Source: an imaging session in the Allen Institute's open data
# VIP cells in one mouse's visual cortex prefer a walk to a sprint, and the shallow ones fire in the pauses

VIP interneurons are often described as the cortex's gauge of arousal: the animal moves, its pupil widens, and the cells fire. In this mouse they departed from that description in two ways. While pictures flashed, the cells most strongly driven by locomotion were more than twice as active during a walk as during a sprint, although the pupil was just as wide in the sprint. And while the mouse worked for water, the cells nearest the brain's surface were most active late in the motionless pauses between bouts of licking, when the pupil was narrowest.

What most of the cells shared was their reaction to vision. Repeated pictures held them down, and a blank screen released them.

## The circuit and the experiment

VIP cells are inhibitory neurons named for a peptide they make, vasoactive intestinal peptide. Other work has shown that they mainly inhibit somatostatin interneurons, which in turn inhibit the excitatory pyramidal cells. An active VIP cell can therefore lift inhibition from its neighbourhood. Somatostatin cells inhibit VIP cells in return, so the two classes compete. VIP cells also receive input from frontal cortex and from the acetylcholine and noradrenaline systems, which lets the animal's state tip the contest.

The Allen Institute imaged VIP cells carrying the calcium indicator GCaMP6f in a seven-month-old male mouse, head-fixed on a running disc. Six planes were recorded together for 75 minutes, about 11 times a second. Four lay in primary visual cortex (V1) and two in the neighbouring lateromedial area (LM). They held 84 cells, once ten apparent duplicates were set aside. Here "shallow" means the 53 cells at 75 to 154 µm below the surface, and "deep" the 31 at 215 to 312 µm. Even the deep cells belong to the upper part of the cortex. An "event" is an inferred rise in a cell's calcium. It probably reflects several spikes, so event rates are far below firing rates.

For an hour a photograph flashed for a quarter of a second every three quarters of a second, with grey in between. The mouse earned water by licking when the photograph changed, and 4% of flashes were omitted. The eight photographs were not those it had been trained on, but it had seen them in four earlier sessions. Five minutes of grey screen came before and after, and a film closed the session.

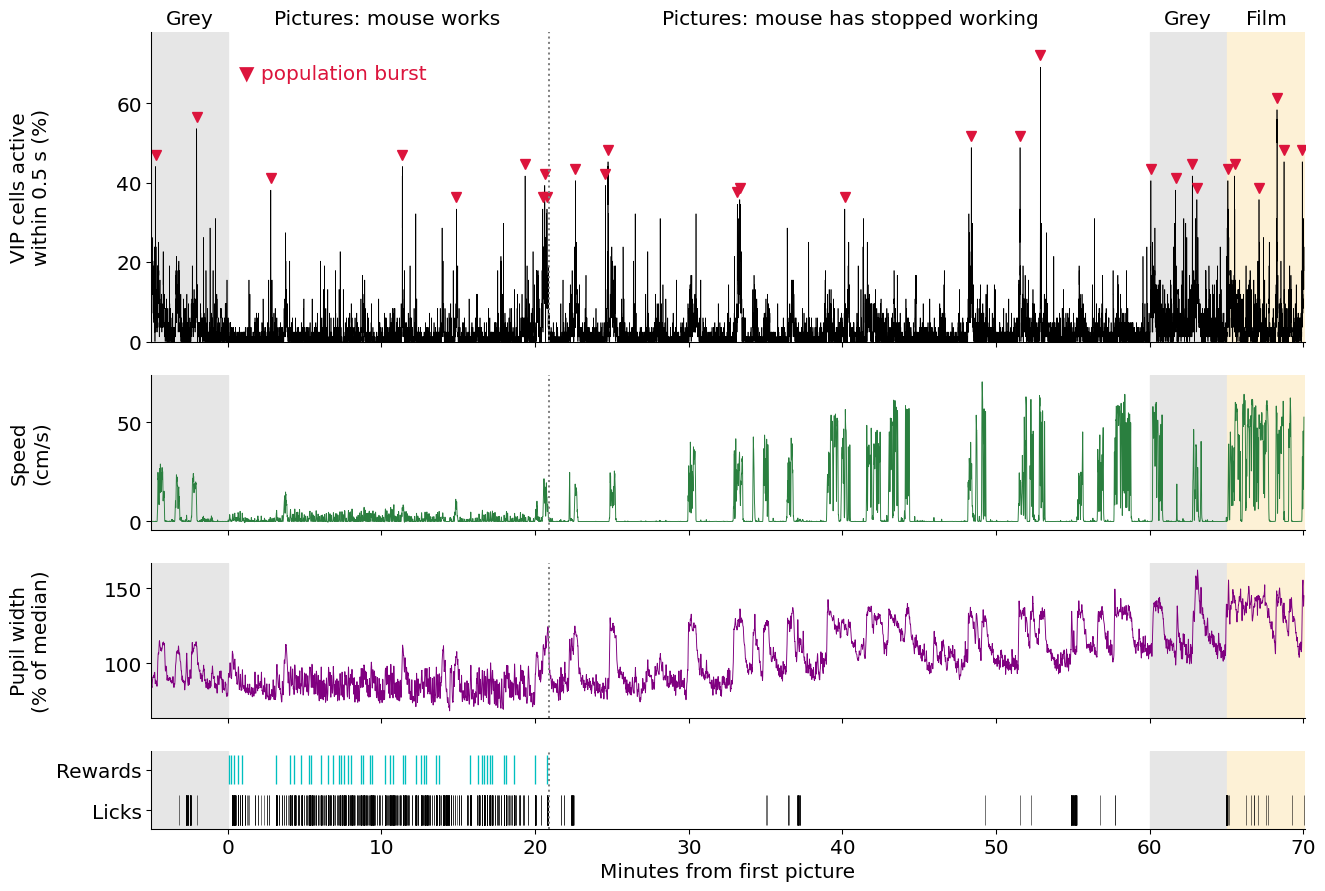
The mouse divided the hour in two. For 21 minutes it worked, hardly ran, and caught 41 of 76 changes. It licked in bouts about every six seconds, and three quarters of those bouts earned nothing. Then it stopped working and ignored all 225 remaining changes. It did not become drowsy: its pupil widened, and it spent a quarter of the remaining time in bouts of locomotion that tended to get faster. The same cells can thus be seen first with licking and little running, then with running and little licking.

## Walking recruits the cells more than sprinting

Locomotion brightened 51 of the 84 cells, as expected from earlier work (Fu and colleagues, 2014). Twenty-five responded strongly, by about half a standard deviation of their own signal or more, and are called locomotion cells here. They included 15 of the 31 deep cells but only 10 of the 53 shallow ones. Dipoppa and colleagues (2018) likewise found that deeper VIP cells follow running more closely. Depth was not a strict rule, since none of the six V1 cells at 270 µm was a locomotion cell.

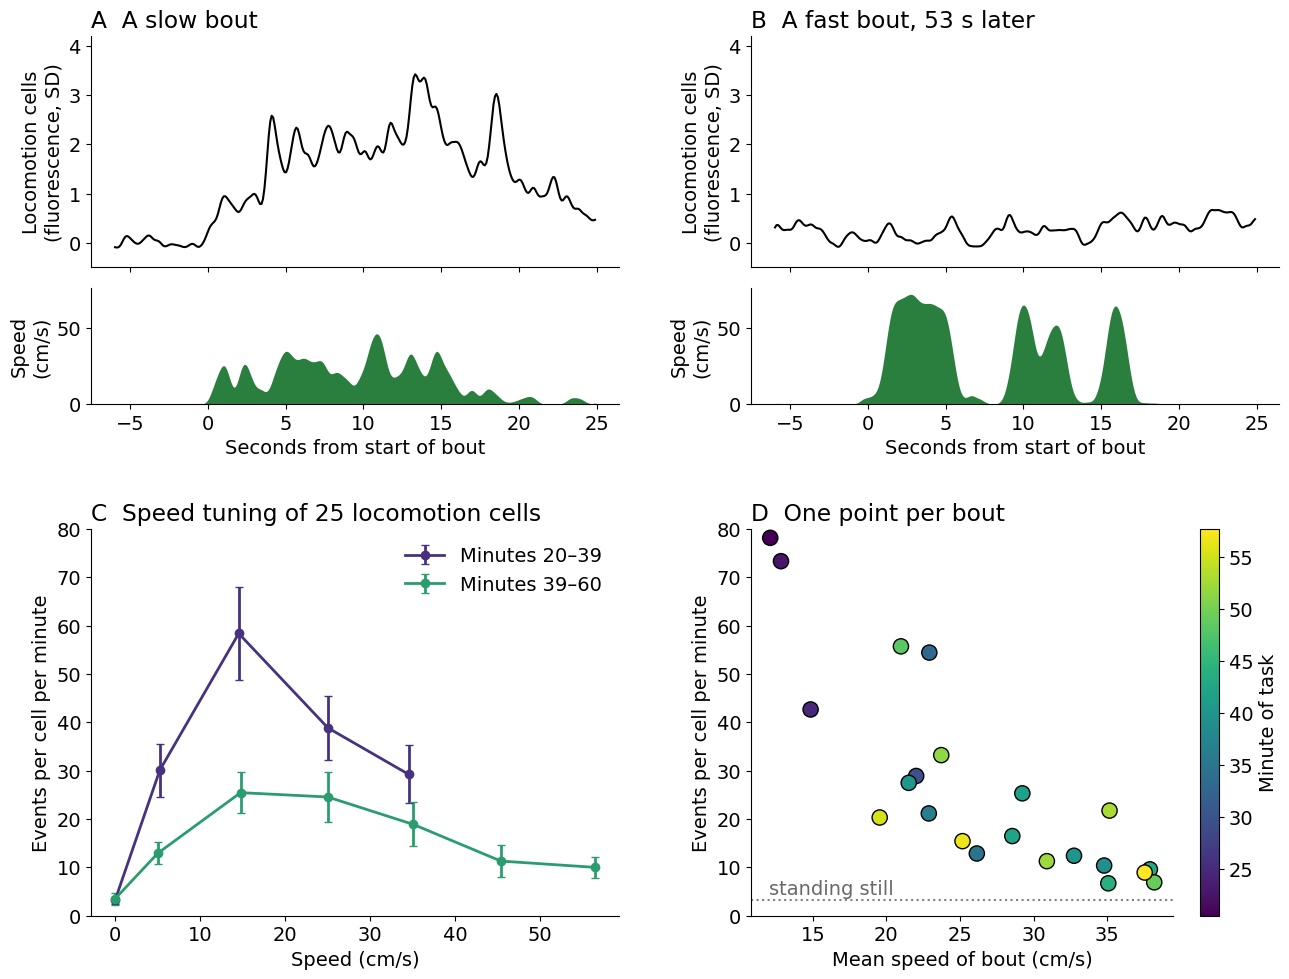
The locomotion cells produced about 3 events per minute while the mouse stood still, 42 when it moved at 10 to 20 cm/s, and only 11 above 40 cm/s. That fourfold gap overstates the effect of speed. Nearly all the sprinting came after minute 39, and by then the same walking pace gave 25 events per minute, down from 58 earlier. Within that last stretch walking still beat sprinting, by 25 events per minute to 11, and did so in 24 of the 25 cells. The upper panels show a particularly vivid pair of bouts, less than a minute apart.

Across the 22 long bouts after the twentieth minute, the faster the bout, the weaker the activity (rank correlation −0.84). The relation held in V1 and LM separately, and for all 84 cells taken together.

Several dull explanations fall short. Faster bouts came later, but allowing for time leaves a correlation of −0.79. Allowing also for pupil size, brain movement and the length of the preceding rest leaves about −0.6. Late in the hour the pupil was equally wide in sprints and walks. Cells that locomotion did not excite dimmed by only about 5% during sprints, far too little for an optical loss to account for the fall.

The cells were not simply reading a speedometer, however. Within a single bout, fast moments gave only about a fifth less signal than slow ones, and did so in just 9 of 13 bouts. Most of the difference lay between whole bouts. Nor was there a clear decline on the grey screen after the task. There walking gave 31 events per minute and sprinting 27, though that rests on only 10 seconds of the one and 24 of the other.

One guess is that walking and sprinting were different behavioural states, with different amounts of acetylcholine or frontal input reaching the cortex. Another follows from the finding that locomotion also boosts the visual responses of somatostatin cells (Pakan and colleagues, 2016; Dipoppa and colleagues, 2018). If their drive keeps growing with speed after the drive to VIP cells has levelled off, they would win the contest in a sprint. That would fit a decline that depends on the pictures.

## Shallow cells fire in the pauses between licks

While the mouse worked, its state cycled every few seconds. It held still as its pupil narrowed. Then it licked and nudged the disc, and the pupil widened by about 12%.

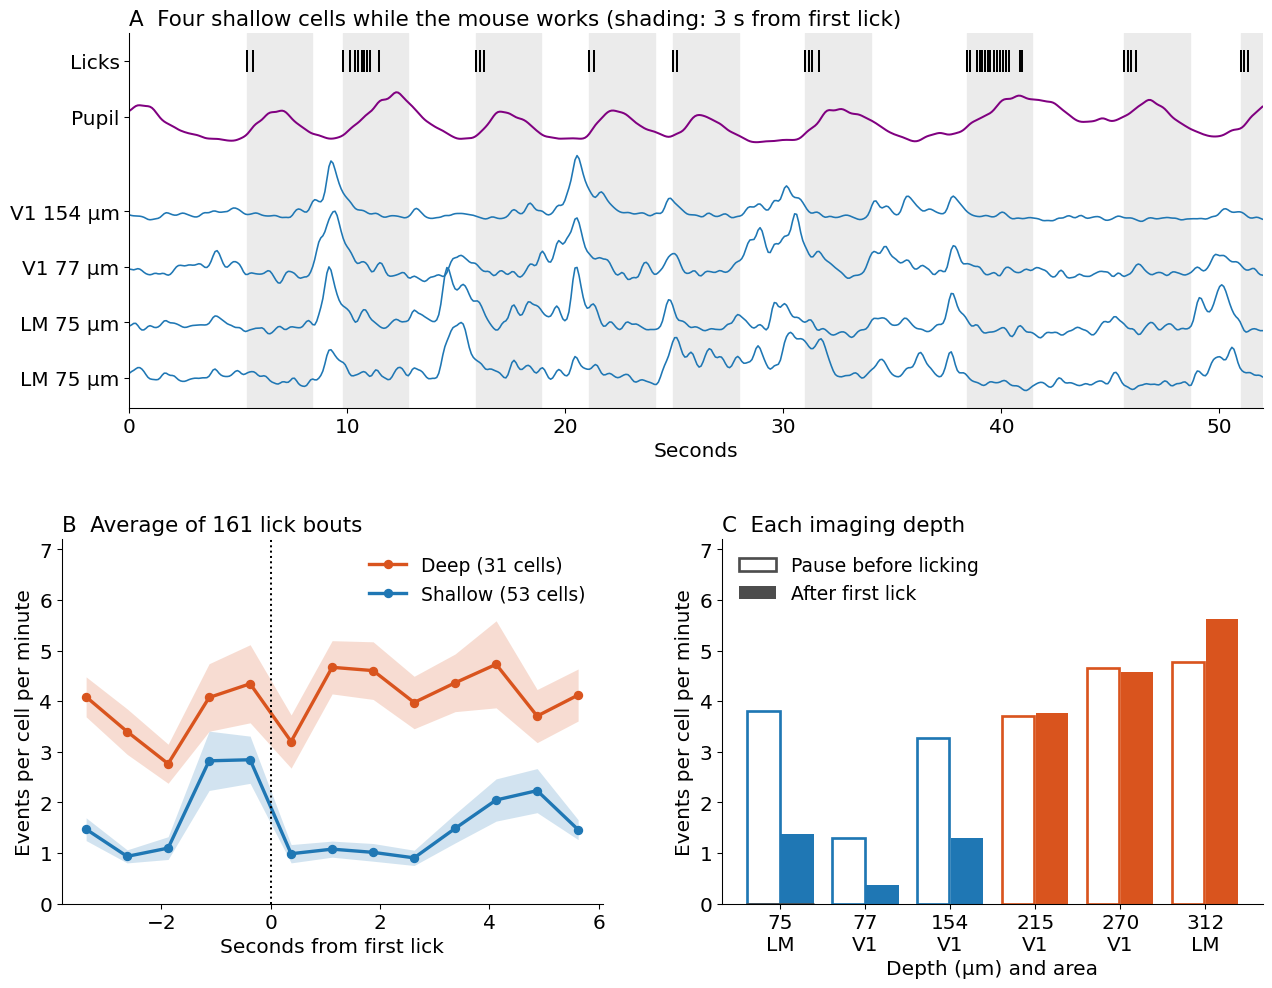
Shallow cells were active late in the still part of this cycle, often together in V1 and LM, as the four selected cells in the top panel show. Over 161 lick bouts, shallow cells climbed from 1.0 to 2.8 events per minute in the last second and a half before licking, and were back at 1.0 between one and three seconds after it began. They stayed quiet for about three seconds after the last lick and then recovered. Deep cells showed no such fall, going from 4.2 to 4.4.

The fall was 60 to 70% in each of the three shallow planes and absent from all three deep ones. Individually, 24 cells fell significantly, 21 of them shallow, and only three rose. The activity came in clumps, with a tenth of the pauses holding 60% of it, but a smaller fall remained without the most active lick bouts.

Neither water nor the picture change was needed, although the lick cannot be separated from the movement and pupil widening that came with it. Shallow cells fell from 2.3 to 1.0 events per minute around unrewarded licks, and did not fall at all after changes that the mouse ignored. Reward itself brightened at most 14 cells relative to the preceding pause. That contrasts with the recruitment of most VIP cells by reward in mice first learning an auditory task (Szadai and colleagues, 2022).

A cell's behaviour during licking predicted its behaviour during locomotion later in the hour. The ten shallow locomotion cells barely changed with licking, from 3.7 to 3.2 events per minute. The other 43 shallow cells fell fivefold, from 2.6 to 0.5. Depth may be a marker for a difference between kinds of cell.

Other work offers a candidate. Bugeon and colleagues (2022) found that most VIP cells in V1 are more active during running, but that one type, thought to lie in layer 1 and marked by the gene for reelin, prefers rest. The pause cells may include that type, although nothing here identifies them molecularly.

They were not simply cells of rest or low arousal, however. Shallow cells preferred a narrow pupil during work and on the grey screen, but not when the mouse sat idle in front of the pictures. Running did not silence them either. Twelve shallow cells dimmed during locomotion, but only one cell in the whole sample produced significantly fewer events. The dimming may be optical, since changes in blood vessels are known to alter such signals (Yogesh and colleagues, 2025).

Work seems to have set when the shallow cells fired more than how much. They averaged 1.6 events per minute over the working period and 1.4 in the idle mouse, against nearly 7 when it sat before the grey screen. Their activity before a change did not reliably predict whether the mouse caught it.

## By the fifth session, the pictures suppress the cells

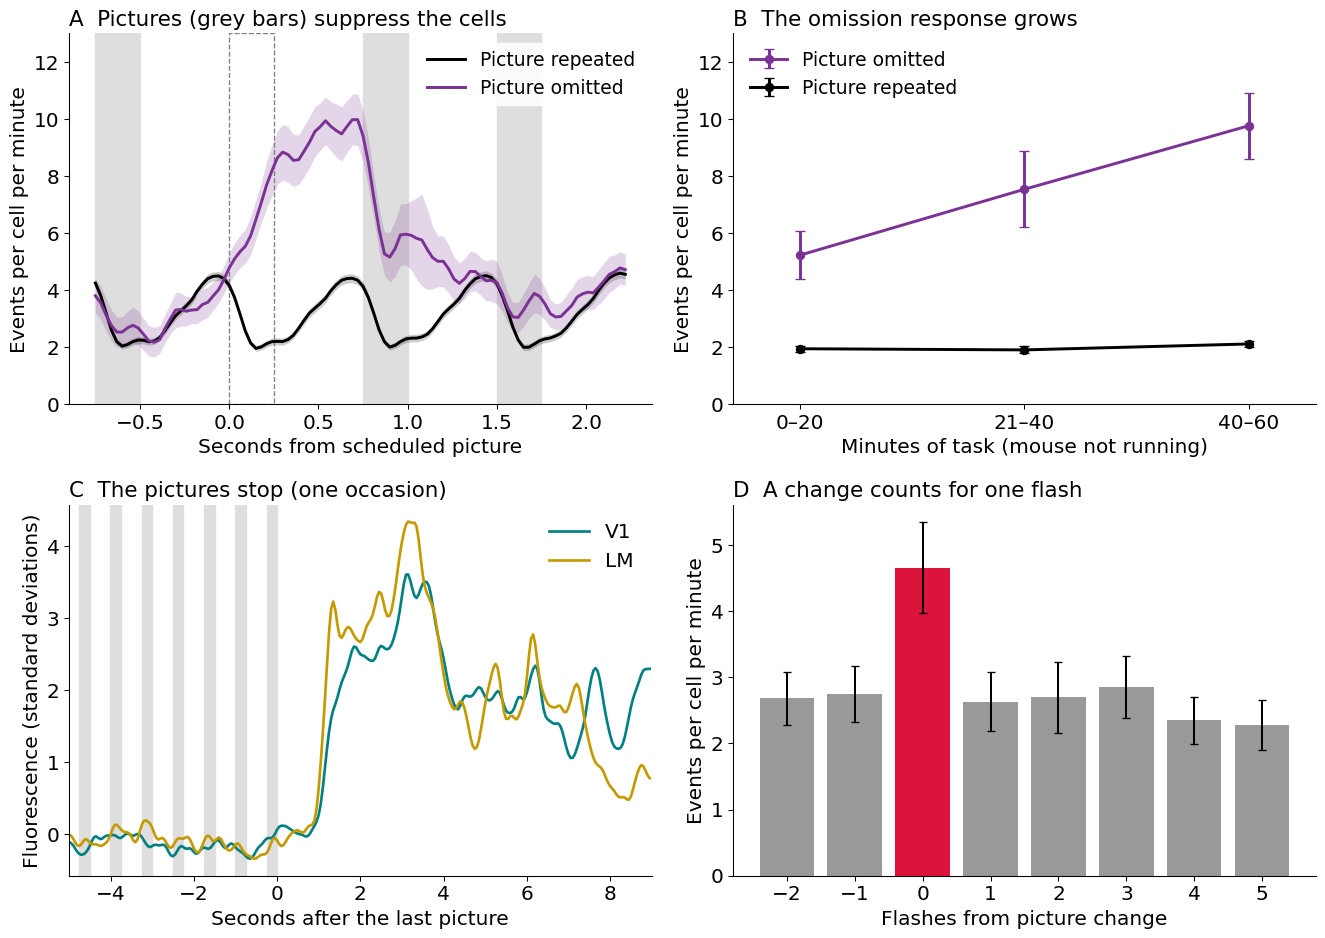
VIP cells are known to be excited by novel pictures and suppressed by familiar ones (Garrett and colleagues, 2020). After four earlier sessions, these pictures already acted as familiar. Each repeated flash halved the event rate within about 0.15 seconds, from 4.5 to 2 per minute, in both areas. Activity then climbed through the grey gap until the next flash cut it down. Forty-two cells were significantly brighter at the end of the gap than just after the picture, and only three showed the reverse.

When a flash was omitted, the climb continued to about 10 events per minute, until the next picture ended it. Omissions excited 52 cells, including 17 of the 25 locomotion cells and 20 of the 33 that locomotion did not excite. This response cut across the division by behaviour.

An omission may show only the beginning of the release. When the pictures finally stopped, activity rose steeply after about a second and peaked near three seconds, with the mouse motionless and its pupil steady. Five cells had an event in the four seconds before the end, and 58 in the four seconds after. That surge happened only once, but a smaller difference lasted. In the stationary mouse, cells averaged 7.6 events per minute on the grey screen against 2.3 during the pictures, and 79 of the 84 were more active on grey. The grey period before the task also exceeded the task, so the difference is not just a rebound.

The probable mechanism is that each picture recruits somatostatin cells, whose inhibition of VIP cells wears off during the gap. VIP and somatostatin cells are known to prefer weak and strong contrast respectively (Millman and colleagues, 2020). On this reading the omission response needs no expectation of a picture, although the recording cannot exclude one.

## The omission response grows over the hour

The release did not habituate. With the mouse not running, omissions evoked 5.2 events per minute in the first third of the hour, 7.5 in the second and 9.8 in the last. Activity during ordinary flashes stayed near 2 throughout. The response was therefore largest long after the mouse had stopped using the pictures to earn water.

The focus drifted during the session, enough to double or halve the resting brightness of a third or more of the cells. But the 33 cells whose brightness stayed fairly steady also showed growth, from 7.0 to 10.5. Across 106 omissions in the stationary mouse, the response was larger when the pupil was wider (correlation 0.44). The pupil itself widened so steadily through the hour (correlation with time 0.8) that arousal cannot be told apart from the mere passage of time.

One guess is that slowly rising arousal adds excitation which the pictures normally mask. A gap in the pictures would then reveal how much drive has been waiting underneath.

## A new picture counts for one flash, but its identity lingers

A change of picture briefly offset the suppression. For changes that the mouse ignored, so that licking and reward played no part, the event rate during the flash rose from 2.7 per minute for the old picture to 4.7 for the new one. On the very next flash it was back at 2.6, and it declined little thereafter. The extra activity was thus gone after one presentation, within three quarters of a second.

Sixteen cells had a significant change response. Six were among the eight deep LM cells, whose rate roughly doubled, but one small plane cannot separate an effect of area from one of depth. The change response is probably inherited from nearby excitatory cells. Those that prefer the new picture have not yet adapted, and for one flash their pooled input could rival the inhibition.

The cells also carried a faint, steady trace of which picture was being repeated. In 45 cells the level of fluorescence depended on the picture, although this typically explained only about 3% of a cell's variation. Together the cells identified the picture in a single held-out flash 38% of the time, against 12.5% by chance, and running and pupil size did not account for this. The brief rise or dip at each flash was a poorer guide, at 20% or less. Each picture may set a slightly different balance of excitation and inhibition on each cell for as long as it keeps returning.

## Mostly quiet cells join rare bursts across both areas

The median cell produced just 1.2 events per minute during the hour of pictures: 0.9 among shallow cells and 2.6 among deep ones. The eight busiest cells supplied 46% of all events. Even a typical omission-responsive cell had a detectable event on only 8% of omissions, so the smooth average ramp is built from occasional contributions. Events also clustered. In a typical cell, a fifth of the intervals between separate events were shorter than two seconds, against about 5% expected from random timing.

In a typical half second, one cell of the 84 was active. Yet on 28 occasions, marked in the first figure, at least a third were active together, and once 69% were. When the cells' records were shifted independently in time, the fraction never exceeded 15%. Even shifts of a few seconds, which preserve slow changes of state, all but abolished the bursts.

A burst's fluorescence lasted about 1.2 seconds at half its height, and its events about half a second. It typically engaged 41% of V1 cells and 38% of LM cells, and drew on shallow and deep cells about equally. The seconds around the bursts made up 1.3% of the session but held 22% of the median shallow cell's activity. They are probably the top of a continuum, since lowering the bar to a quarter of the cells yields 63.

During the pictures, bursts were about ten times as frequent in locomotion as outside it. But locomotion was not required, as 9 of the 28 occurred without it. Omissions preceded 4 of the 16 bursts during the pictures, where chance would give about one, so a gap may help but was not needed. The bursts' reach across two areas suggests a shared input, perhaps a pulse of acetylcholine. Competition with somatostatin cells could amplify such a pulse, because VIP cells that begin to win remove their own inhibition. Both steps are guesses.

## What the session suggests

In this mouse, VIP activity looked like the outcome of a shared visual brake and more than one source of drive. Familiar pictures restrained most of the cells. Moderate locomotion drove one group, weighted toward depth, while pauses in the task favoured a shallower group, and rare bursts swept up both. An average over all VIP cells, or a straight line fitted to running speed, would hide much of this.

These are observations from one session in one animal. The division by depth was chosen after seeing the data, and a few shallow signals may come from dendrites. No somatostatin or pyramidal cells were recorded, so both the source of the brake and the effect on the rest of the cortex are inferred from other work.

